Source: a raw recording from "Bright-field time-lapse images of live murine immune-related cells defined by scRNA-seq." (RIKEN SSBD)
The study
The depositors filmed single live mouse cells, then isolated each with an automated cell picker and assigned its type by single-cell RNA sequencing. One set covers three cell lines (T cell, leukemia, hematopoietic progenitor), apparently imaged as a mixture (inferred from the file name); another covers primary blood CD4+ T, CD8+ T and B cells.

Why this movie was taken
It is one of many recordings in a collection pairing live-cell images with sequencing-defined types, and was not chosen for a particular event. This cell was typed as the leukemia line. Single panel, greyscale transmitted light, one focal plane, Nikon Ti2-E, 20x objective. There is no fluorescent marker; brightness is optical contrast and depends on focus. 30 frames, 1 min apart, 0 to 29 min. The field is 32 x 32 µm, enlarged 4x from 100 x 100 px (0.08 µm per pixel as shown), so fine detail is limited. Contrast is fixed; no frames were dropped or averaged. The crop appears to be re-centred on the cell (inferred), so travel cannot be measured. No treatment or stimulus is recorded; medium, temperature and substrate are unknown. No structure is labelled.

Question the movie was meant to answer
What do the shape, outline and internal texture of this cell look like over 29 min, and do they change?

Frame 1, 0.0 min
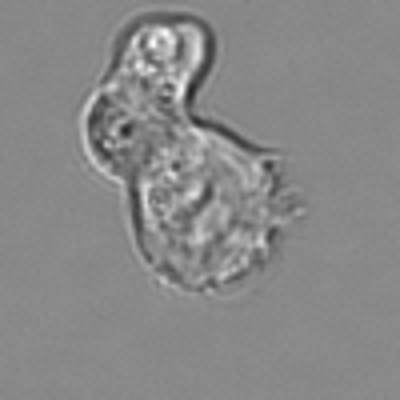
This is a single mouse leukemia cell, a blood-lineage cell whose shape depends on the balance between its actin cortex and membrane. In other leukocytes, actin polymerization pushes out thin ruffles and spikes, while myosin II contraction raises internal pressure, narrows the cell and drives smooth blebs or a rear uropod. With no stimulus recorded, the movie probes how the cell reshapes itself unprompted over 29 min, before its identity is read from RNA.

The cell is already strongly polarized, far from the round form of a resting suspended cell. Its broad body, about 11 µm across, carries a ragged margin with fine projections on one side, probably actin-rich ruffles or filopodia. The opposite end narrows at a waist into smooth-edged lobes, which suggests cortical tension or bleb-like swelling. The end lobe holds bright, rounded granules or vacuoles, and the body has a mottled texture in which no nucleus can be identified with confidence.

The simplest reading is a migrating cell with a ruffling front and a uropod-like rear, but one frame cannot give direction. A small second cell pressed against it, or blebbing from stress, also remains possible. The side lobe's reversed edge contrast probably means it lies at a different height.

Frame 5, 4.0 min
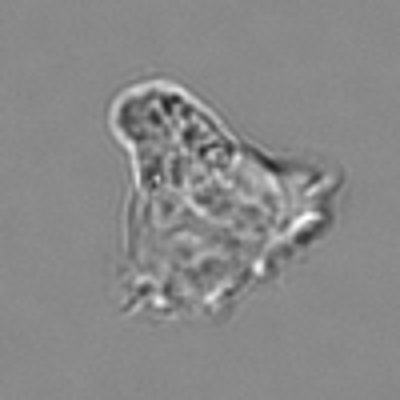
The cell crawls about 19 µm toward its ruffled end in four minutes while remodelling both ends. Judged against the fixed background, its centre advances roughly 2–7 µm each minute, fastest after 2 min, and the granular end trails. Within the first minute the end lobe shrinks to a small remnant, and by 2 min it is gone, leaving the former side lobe as a persistent granular knob. Fast retraction like this fits actomyosin contraction at the rear, with the contents probably squeezed back toward the body.

Nearer the front, a smooth bulge swells on the body's flank at 1–2 min, then subsides as a thick ridge rises beside it at 3 min. By 4 min the body has opened into a fan with folds and spikes along its broad leading edge. The bulge is probably pressure-driven, the folds actin-driven ruffles, though tilting of the cell could contribute.

The waist has now widened, and granules extend from the knob into the body, which weakens the second-cell idea. A trailing, granule-rich knob fits a uropod: in migrating T cells, endo-lysosomes gather there (PMC13503823).

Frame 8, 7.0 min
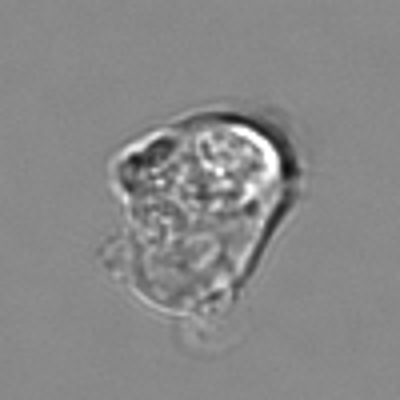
The cell slows its crawl and trades its spread, ruffled fan for pressure-driven lobes, then draws into a compact body. At 5 min a smooth, rounded bulge about 7 µm across swells from the flank beside the granular knob. Its interior is almost granule-free, as expected if cytosol pushes out membrane where the cortex is weak or detached, while stiff spikes, probably actin bundles, still project from the opposite margin.

By 6 min that bulge has been absorbed into a smoother body, most spikes are gone and a second lobe stands on the other side of the knob. By 7 min this lobe has flattened into a broad dome and the knob has shrunk to a low corner. Such turnover within a minute or so fits blebs retracted by a rebuilt actomyosin cortex, though rolling of the cell could contribute.

The front–rear axis survives these lobes. The cell's centre still moves away from the knob, by only 1–2 µm per minute while the lobes turn over and about 3.4 µm in the last minute. Blebbing beside the rear therefore accompanies slower travel without redirecting it. Faint veils at the advancing end may be new thin protrusions or out-of-focus blebs.

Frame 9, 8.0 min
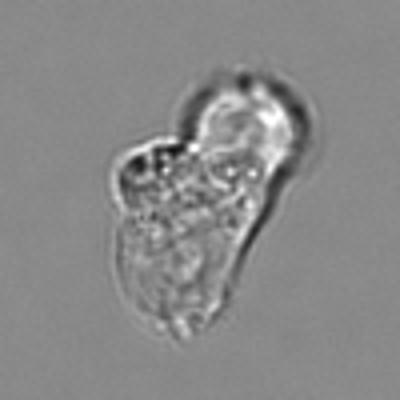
The cell stops advancing and releases pressure through a new large bleb at its former rear. Within a minute, the broad dome beside the granular knob rounds into a nearly spherical lobe about 7–8 µm across, set off from the knob by a sharp notch. Its interior is mostly smooth, while bright granules stay behind a faint arc at its base. This fits cytosol pushing membrane outward where the cortex has weakened or detached, with the arc possibly old cortex that holds organelles back. The nucleus bulging into the lobe could also exclude granules and cannot be ruled out.

The knob persists, and the whole cell lengthens from roughly 16 to 20 µm as the body tapers to a small tuft at the former leading end. The faint veils there have gone or merged into the outline, so they were short-lived.

The lengthening comes mostly from the bleb: its end extends nearly 3 µm, the tuft less than 1 µm, while the cell's centre shifts only about 1.5 µm sideways. Repeated lobes next to the knob suggest this side of the cortex is a recurring weak point. The old direction of travel has therefore stalled as the bleb appears, though stress could also produce such a lobe.

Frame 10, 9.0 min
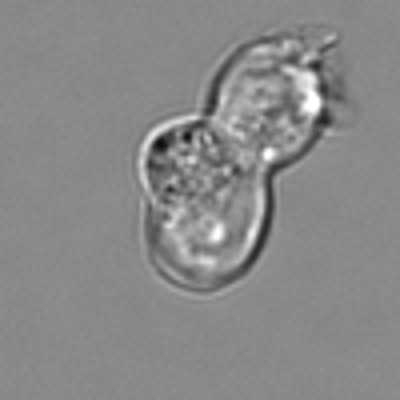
The cell turns its newest bleb into a protrusive end and starts moving that way, reversing its earlier direction of travel. In one minute the lobe enlarges to about 9 µm, and its outer margin, nearly smooth before, now bears a bright fold, a short spike and faint veils. This suggests that actin has reassembled under the bleb membrane and is driving ruffles. Fine granules now fill much of the lobe and the arc at its base is gone, as expected if the old cortex broke down and cytoplasm flowed in. This weakens the idea that the nucleus alone filled the lobe.

The cell's centre moves about 2 µm toward the lobe, so the switch is not just an effect of rolling. At the opposite end the tuft has been withdrawn and the body has rounded into a smooth dome. The waist, still about 7 µm wide, may be an actomyosin ring squeezing cytoplasm forward. It could resemble an early cleavage furrow, but no mitotic rounding preceded it. The granular knob stays within about 1 µm of its place at the flank while the cell reorganizes around it, so it may be an anchored patch as the old rear role passes elsewhere.

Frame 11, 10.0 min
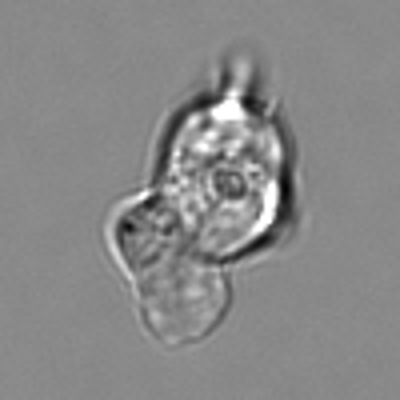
The cell shifts most of its contents through the waist into the protruding end as it advances about 2 µm that way, leaving a smaller, emptier lobe behind. With the granular knob as a landmark, the ruffled lobe has grown from about 9 µm across to a granule-packed body roughly 11 by 13 µm. The former body now extends beyond it as a pale lobe about 7 µm wide. This fits actomyosin squeezing cytoplasm forward. A fresh bleb is less likely, because the far end of the pale lobe lies about 2 µm inside where the former body ended a minute ago; tipping in depth could still exaggerate the transfer, since the larger part's strong edge seems to overlap the pale lobe at another height.

The two halves have become unequal and the waist has not pinched in, which makes the cleavage-furrow idea unlikely. At the leading end, the broad fold and veils have given way to a blurred stalk on a bright base, probably ruffles gathered into a protrusion out of the focal plane. A ring about 2 µm wide now shows inside the main body, possibly a vacuole or a nucleolus.

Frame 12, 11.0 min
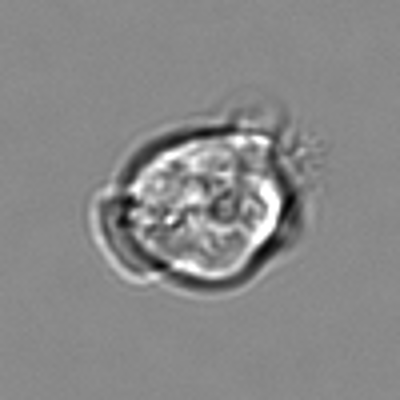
The cell pauses and rounds up, ending the two-part shape of the last few minutes. The pale lobe, about 7 µm wide at 10 min, has vanished. The main body is now a single granule-packed mass roughly 14 by 12.5 µm with a smooth outline and no waist. The leading end, including its stalk, pulls back by about 4 µm while the trailing edge comes in by only about 2 µm, and the cell's centre shifts sideways without advancing. The body has therefore probably drawn in from both ends and merged with or settled over the pale lobe, as cortical contraction would do, more than squeezed its last contents forward.

The granular knob has flattened into a thin, smooth crescent along the flank, its granules probably drawn into the body or covered by it. The out-of-focus stalk has collapsed, leaving a faint rounded veil and, beside it, a tuft of fine spikes, probably filopodia or membrane remnants. Protrusive activity therefore lingers at that end, but the new polarity no longer shapes the whole cell.

The 2 µm ring persists through this reshaping, so it is probably a real organelle, still either a vacuole or a nucleolus.

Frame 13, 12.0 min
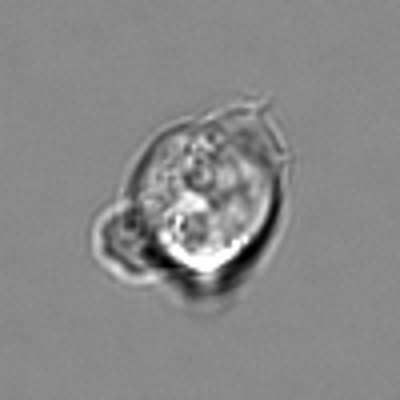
The cell breaks its brief rounding, rebuilds a protrusion where the faint veil and spike tuft lingered a minute ago, and moves about 5.5 µm in that direction. A thin, granule-poor sheet about 6 µm across now caps that end, its nearly straight edges meeting at spiky corners. A pressure-filled bleb would bulge outward, so this shape suggests membrane stretched between stiff actin bundles, probably with branched actin filling the sheet.

On the flank, the thin crescent has become a rounded lobe roughly 5 by 6 µm containing dark granules. Cytoplasm probably flowed back through a persistently weak patch of cortex, or the body moved off a lobe it had covered; either way, the flattening at 11 min was temporary, not the end of the knob. Opposite the sheet, the body narrows to a blunt, blurred tip with very strong edge contrast, consistent with a thick, possibly contracting end out of the focal plane.

Front and rear limits advance by similar amounts, so the whole cell travels rather than merely stretching. Front–rear polarity has been renewed, with the sheet leading and the knob behind. A similar ring remains inside, shifted with the surrounding cytoplasm; its identity is still open.

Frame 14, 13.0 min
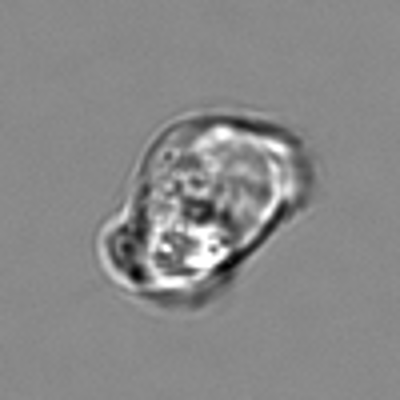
The cell moves about 3.4 µm further in the same direction as the spiky sheet built a minute ago folds away or fills in, and it tightens into a smoother, oblong body about 18 by 12 µm. A thick, blurred cap with strong edge contrast replaces the sheet. Because the leading margin has advanced about 3 µm rather than drawn back, the sheet was probably overtaken by the thicker body or curled up out of the focal plane. The bright blunt tip has flattened, while the granular lobe has lost its narrow neck and merged broadly with the body. Cortical contraction with cytoplasm flowing through the widened neck could do this, although tipping or rolling could also hide the sheet and realign the lobe.

The lobe now lies nearly in line with the blurred end and trails it, as a rear should. Granules crowd the lobe's side of the body, leaving a smoother, rounded region roughly 5 by 7 µm toward the cap, a plausible nucleus. A dark ring, if it is the same one, sits outside that region among the granules, which favours a vacuole over a nucleolus.

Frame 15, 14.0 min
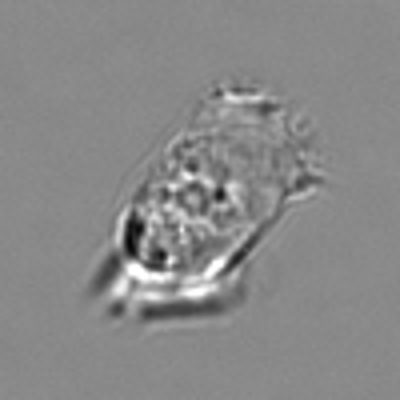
The cell spreads its curled-up end into a broad, thin protrusion but pauses its advance. The thick, blurred cap has opened into a low-contrast, granule-poor sheet about 11 µm across, edged with folds and short spikes. This suggests actin-driven ruffles and filopodia flattening that end, and its return where the 12 min sheet stood supports a persistently favoured front. The leading limit stays almost where the cap was, so the end has thinned and widened in place rather than pushed ahead.

At the opposite end, the granular lobe no longer stands out, and the body ends in a blunt edge with strong, blurred bands, consistent with a thick rear lifted out of focus. These bands reach about 3–4 µm farther back than the rear did a minute ago, so the rear has relaxed, slipped or tilted outward. Straight flanks between the two ends suggest membrane and cortex under tension. Tipping could also thin one end and raise the other.

Granules remain toward the rear, with a similar 2 µm ring among them, still favouring a vacuole. The smooth region proposed as a nucleus has lost its clear border, so that reading is now weaker; it may be partly thin cytoplasm.

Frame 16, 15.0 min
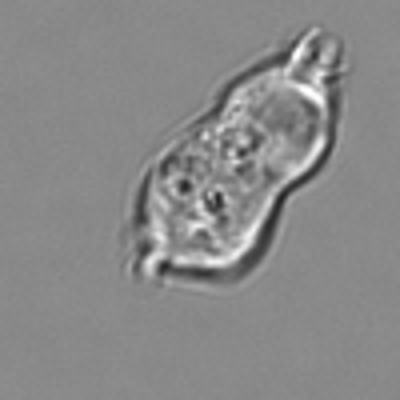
The cell surges about 5.5 µm forward along the same long axis, swapping its flat, ruffled front for a swollen, rounded one. The thin sheet with its folds and spikes is gone; in its place is a smooth lobe about 8–9 µm across, tipped by a small folded cap roughly 4 µm wide that is probably what remains of the sheet. The rear comes up by 4–5 µm while the front pushes out by about 7 µm, so rear contraction probably drove cytoplasm forward as the sheet's actin scaffold collapsed. The shallow waist behind the lobe suggests local cortical tension.

Granules stop near this waist, leaving a smooth, rounded area about 6 µm wide in the lobe. Its return near the cap, as at 13 min, revives the nucleus reading, although a cytosol-filled bleb would also exclude granules.

The rear's broad, blurred bands have given way to a sharper outline with one small bright corner knob, perhaps a tail remnant or adhesion point. The rear has therefore probably settled closer to the focal plane, so some tipping is likely. The 2 µm ring is no longer identifiable.

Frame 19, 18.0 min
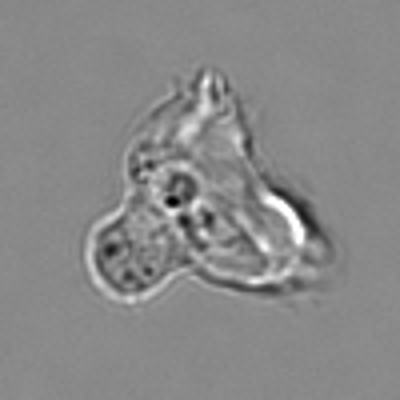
The cell travels about 5 µm further, squeezing much of its contents toward the ruffling side and then spreading that side into a broad, thin sheet as it slows. By 16 min a deep notch separates a smooth rear lobe about 9 µm across from a spiked front body. By 17 min the rear has shrunk to about 6–7 µm while the front has widened and carries a thick stalk. At first the rear catches up by about 4 µm while the front holds its place. This fits rear actomyosin contraction driving cytoplasm through the neck, although tipping could alter the apparent sizes.

By 18 min the front forms a granule-poor fan, with bright folds and spikes at one corner and a thick, blurred ridge at the other. Actin has probably spread the membrane between them. The rear lobe has not emptied further and still holds dark granules, so the transfer has paused, and travel has dropped from about 3.5 to 1 µm per minute.

A ring about 2 µm wide shows again among granules at 17–18 min, favouring a vacuole. A paler, 3 µm ring in the smooth front region at 16 min could be a nucleolus, but its disappearance leaves the nucleus unplaced.

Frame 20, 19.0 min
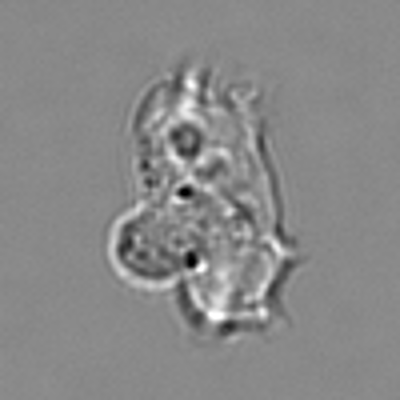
The cell reorganizes its broad fan into a long body with protrusions at both ends, leaving the former rear lobe on its flank. The thick ridge at one corner has given way to an angular, granule-poor extension about 6–7 µm wide, with straight margins and pointed corners. This suggests membrane held taut between actin-rich points or attachments, rather than a pressure-rounded bleb. The opposite end keeps its spikes, and the long edge between them is nearly straight, as if under tension. Rotation in depth could contribute.

The flank lobe has not been cut off: its neck has opened, and its mottled contents run continuously into the body up to a curved boundary. The transfer that paused at 18 min may have resumed, or this rounded compartment may be the nucleus, though no complete envelope is visible.

The ring, now roughly 2.5 µm wide, lies outside that boundary and about 3–4 µm from a very dark granule that nearly touched it a minute ago, if both are the same bodies. Their separation suggests independent organelles and still favours a vacuole.

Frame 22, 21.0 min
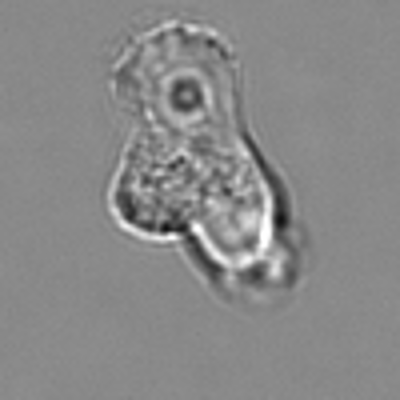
The cell moves about 4 µm toward its ring-bearing end and sorts itself into three zones: a thin, rounded protrusion, a granule-packed middle and a contracted, lifted tail. At 20 min the angular extension has become a smooth-edged swelling with bundled spikes at its corner. By 21 min it has narrowed to a bright-rimmed lobe about 6 µm wide with a blurred knob beyond it, probably its spikes and folds gathered up as the cortex contracted.

The opposite end, a ragged slope at 20 min, rounds within a minute into a low-contrast lobe about 10 µm across with a finely scalloped edge. That suggests small actin ruffles rather than a smooth bleb, and since the cell travels this way the lobe is its working front. The flank lobe broadens into the granular body, supporting renewed mixing across its neck, though tipping could contribute.

The ring, about 2.5–3 µm wide, now sits alone in the granule-poor lobe. A vacuole, perhaps a macropinosome, still fits, but smooth surroundings reopen the nucleolus reading. Its concentric halo is probably diffraction, not a nuclear envelope.

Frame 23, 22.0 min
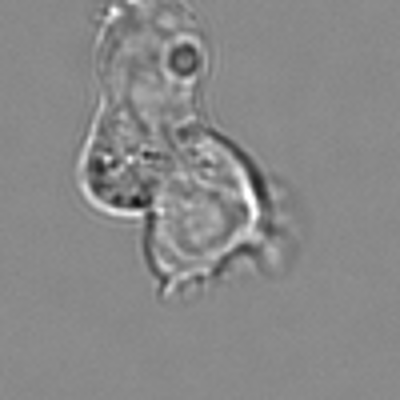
The cell relaxes its contracted tail and spreads it out again, while the front stretches past the edge of the crop. Within a minute, the bright-rimmed, lifted tail widens from about 6 to 9 µm into a rounded lobe with a visible interior. Its margin now has short spikes and concave edges, suggesting membrane held taut between actin-rich points or adhesions. The lobe may also have settled nearer the focal plane.

The granule-packed middle has split up: dark granules crowd the flank lobe, a few line the tail's other side, and oblique dark lines cross the neck, probably membrane folds or tension ridges. The tail lobe now contains a smooth, rounded area about 5–6 µm wide, partly bordered by curved edges, which is a plausible nucleus.

The ring now sits against the front lobe's side margin, far from that area. This weakens the nucleolus reading I reopened at 21 min and favours a vacuole or other refractile body.

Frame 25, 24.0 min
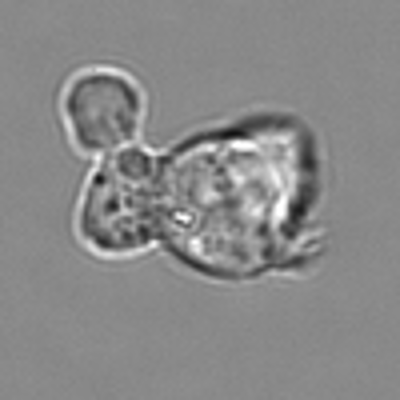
The cell brings its former tail forward in a large stride, so that the thin front of 22 min is overtaken and left as a small side lobe. In two minutes the cell's centre moves about 11 µm and the tail's far edge about 15 µm in the direction the front had extended, while the front's tip does not draw back. By 23 min the front has lost its ruffles and become a smooth lobe about 8 µm wide. By 24 min it is a nearly granule-free ball of about 6 µm on a neck narrowed to roughly 3–4 µm. Meanwhile the tail loses its concave, spiky edge and swells from about 9 to 12–13 µm, keeping only a tuft of spikes at one corner. Release of tail attachments and cortical contraction could haul the body up and empty the old front through the neck, although passive drift or tipping may contribute.

The granular lobe persists between the two, so the cell is now three connected compartments; nothing has separated. A round body of about 2.5 µm, plausibly the earlier ring, sits beside the narrow neck, suggesting it has left the old front. The smooth area I proposed as a nucleus at 22 min has given way to mottled cytoplasm, so that reading weakens. A bright refractile body near the inner junction is of unknown identity.

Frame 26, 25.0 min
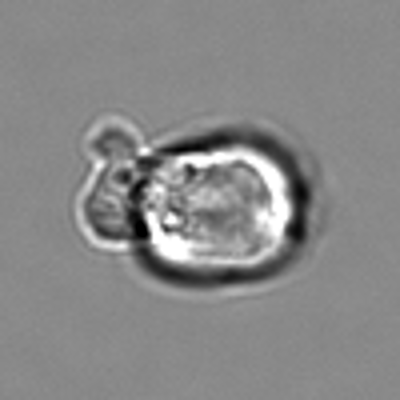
The cell continues to gather itself into the former tail, which rounds up while the other two compartments shrink. Within a minute the granule-free ball falls from about 6 to 4 µm and the granular lobe loses most of its dark granules, leaving fine stripes that are probably folds in slackening membrane. Small granules now cluster just inside the main body, as expected if contraction is drawing cytoplasm through the junction.

The main body, roughly 13–14 µm across, has lost its corner spikes and is smooth all round. Its thick, strong edge bands suggest a taller, rounder mass with a tense cortex, lying at a different height from the thin lobes; a focus shift could exaggerate this. The dark arc now facing the lobes is probably this body's overhanging edge, since contents were continuous there a minute ago, rather than a separating septum.

The refractile body stays near the junction, but the ring cannot be identified. The finely mottled interior beyond could hold the nucleus, though no envelope shows.

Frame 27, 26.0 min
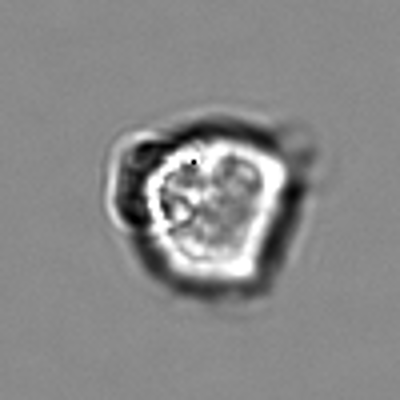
The cell draws into one compact mass as its main body settles back over the granular lobe, and a new protrusion may be starting on the far side. In one minute the small granule-free ball disappears and the striped granular lobe is reduced to a dark, low cap about 3–4 µm deep. The whole cell shortens from about 18–19 to 16 µm. Cortical contraction could return some cytoplasm to the main body, but the lobe's outer margin moves in by only about 1 µm while the body's edge comes about 1.5 µm back toward it. Much of the lobe may therefore be overlapped by the taller body rather than absorbed.

The main body is less elongated but now angular, with straight flanks meeting at blunt corners, so last minute's smooth rounding did not last. Uneven cortical tension or attachment points could hold these corners. A faint veil about 3 µm wide appears beyond the corner opposite the cap, probably an early ruffle or bleb out of focus.

The refractile body stays near the cap, now framed by dark lines that may be folds or vacuole edges. An oval with a bright centre near the veil-bearing corner could be a vacuole or nucleolus; I cannot link it to the earlier ring.

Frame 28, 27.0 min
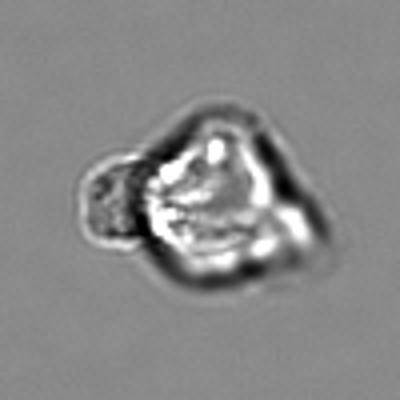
The cell reverses its compaction, exposing the granular lobe again while pulling out a pointed corner on the opposite side. The low cap becomes a lobe about 5 µm deep and 7–8 µm wide, with a smooth rounded margin and small granules inside. Its outer margin moves by only about half a micrometre, whereas the body's edge shifts nearly 2 µm away from it. The body has therefore mainly moved off a lobe it had covered, although some cytoplasm may also have been pushed back through a weak patch of cortex. A lobe that keeps its place while the body shifts could be anchored to the surface.

The body becomes roughly triangular, and the whole cell lengthens from about 16 to 20 µm, almost entirely through the new corner. Its tip is blurred and bright-edged, with no spikes resolved; the earlier veil has disappeared from its former corner, so it may have been withdrawn or rolled away. Streaks run from the lobe junction toward the tip, suggesting folds or cortex stretched along this axis. A smooth central area about 4 µm wide could be nucleus, but no envelope shows, and the refractile bodies can no longer be matched.

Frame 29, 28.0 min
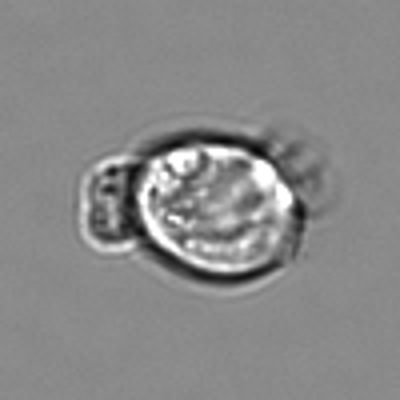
The cell lets go of its pointed corner and rounds its main body into a smooth oval about 13 by 11 µm, while the exposed lobe keeps its size. The whole cell shortens from about 20 to 18 µm, and the streaks that ran toward the tip give way to scattered granules. This supports reading them as folds or cortex under tension, relaxed once the tip's actin scaffold or attachment failed and cortical contraction evened out the surface.

The lobe stays about 5 by 8 µm, with a flatter, slightly indented outer edge, so the withdrawn tip's contents probably went mainly into the body. Beyond the body's opposite side, a faint, blurred veil about 5–6 µm across appears beside a thin, dark lip, probably new ruffles above or below the focal plane, or remnants of the tip tilted aside.

A curved dark line now partly borders a smoother central area about 5–6 µm wide, again a plausible nucleus, though cytoplasmic folds could produce it. A rounded, refractile body near the lobe side is probably a vacuole, but cannot be matched to the earlier ring.

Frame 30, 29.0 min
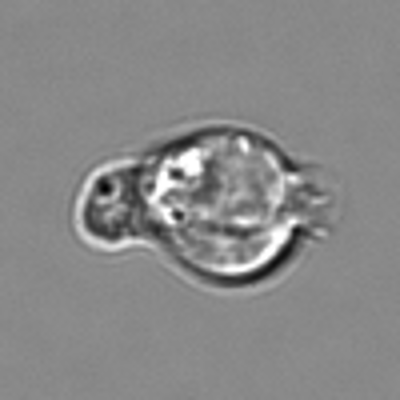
The cell ends the movie polarized again but almost stationary, with a granular lobe at one end and a spiky protrusion at the other. The faint veil of 28 min has been replaced by a tuft about 6 µm wide with distinct spikes 2–3 µm long, probably actin bundles or ruffle edges, now nearer focus. The opposite lobe lengthens slightly, to about 6 by 7.5 µm, and its sharp boundary with the body softens into a broad neck with smooth, concave flanks. The lobe's tip stays put while the body eases less than 1 µm toward the spikes, which fits a held rear and a front that is only starting to pull. Cytoplasm may flow between them as the body rounds to about 12 µm, although settling into one plane could also expose the connection.

Dark granules and a refractile body cluster on the lobe side. The curved dark line persists beneath a smoother area about 6–7 µm wide, strengthening the nucleus reading, though no complete envelope shows.

Over 29 min, the cell has repeatedly rebuilt its lobes and protrusions without dividing or settling into one lasting shape. It did migrate: it ends about 33 µm from where it began, after one clear reversal.

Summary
This leukemia cell crawled while continually rebuilding its shape, probably by alternating actin-driven protrusion with actomyosin contraction that moved cytoplasm between connected lobes. The fixed background texture allows its travel to be followed: it ended about 33 µm from its start, averaging 2.8 µm/min in bursts of up to 6–7 µm/min. It began polarized, with a ragged, spiky margin opposite smooth lobes, and moved about 25 µm toward the ragged end by 7 min, fanning out at 4 min and slowing as rounded bulges appeared at 5–6 min. At 8 min it stalled and blebbed at its former rear; the bleb became ruffled, and at 9–10 min the cell moved that way, shifting most of its contents through a waist. It rounded up at 11 min, then advanced again as thin sheets and swollen fronts alternated (12–18 min). At 22–24 min its tail was brought about 15 µm forward, leaving the old front as a granule-free ball beside a granular lobe. The cell then compacted (26 min) and ended nearly stationary, with the lobe exposed and spikes opposite (27–29 min). Nothing separated or divided. Membrane, cortex and motors were unlabelled, so the mechanism is inferred from shape, timing and travel, and tipping in depth could mimic some transfers.

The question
The movie answers this well for outline, partly for texture. Shape clearly changes, often within a minute: polarized and ragged at 0 min, two-part at 10, nearly round at 11, waisted with a smooth front at 15, three-lobed at 24, and a round body with a lobe and spikes at 29. Margins alternate between smooth curves and thin spikes or sheets, and the changes accompany migration. Internally, dark granules and refractile bodies redistribute, leaving some lobes almost granule-free (15, 24 min). The nucleus is not securely identified; the smooth area at 28–29 min is the best candidate. A single focal plane leaves true volume and rotation unknown. The behaviour varies between cells: of two other leukemia cells measured the same way, one also changed shape and moved 66 µm, while the other soon rounded up and moved 2.5 µm.

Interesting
1. A granular lobe with reversed edge contrast recurs (0, 10, 24, 29 min), and the cell moves away from it in most minutes, as from a uropod. In migrating T cells, endo-lysosomes gather at the uropod (PMC13503823). During the turn at 8–10 min and at 25–29 min it keeps its place within about 1–2 µm, so it may be an anchor. Trailing is well supported; its identity and continuity are only moderately sure, and an attached cell or fragment is unlikely but possible. Test with z-stacks, membrane and DNA dyes, ezrin, lysosome and myosin II labels, and an RNA doublet check.

2. The only full reversal (8–10 min) begins with a bleb at the old rear, and smooth swellings and spiky sheets later alternate at one front (12–15 min). The cell may switch between pressure- and actin-driven protrusion. In T cells with disrupted microtubules, bleb-based movement goes with frequent turning (PMC2808253). The reversal and alternation are clear, their cause uncertain. Test with faster actin and membrane imaging, myosin II or Arp2/3 inhibition, and a viability dye.

3. A 2–3 µm ring appears intermittently (10–12, 17–24 min) in different compartments. A vacuole or macropinosome carried by cytoplasmic flow fits best, with low-to-moderate confidence because its identity across gaps is unproven. Test with fluorescent dextran uptake and a DNA dye.

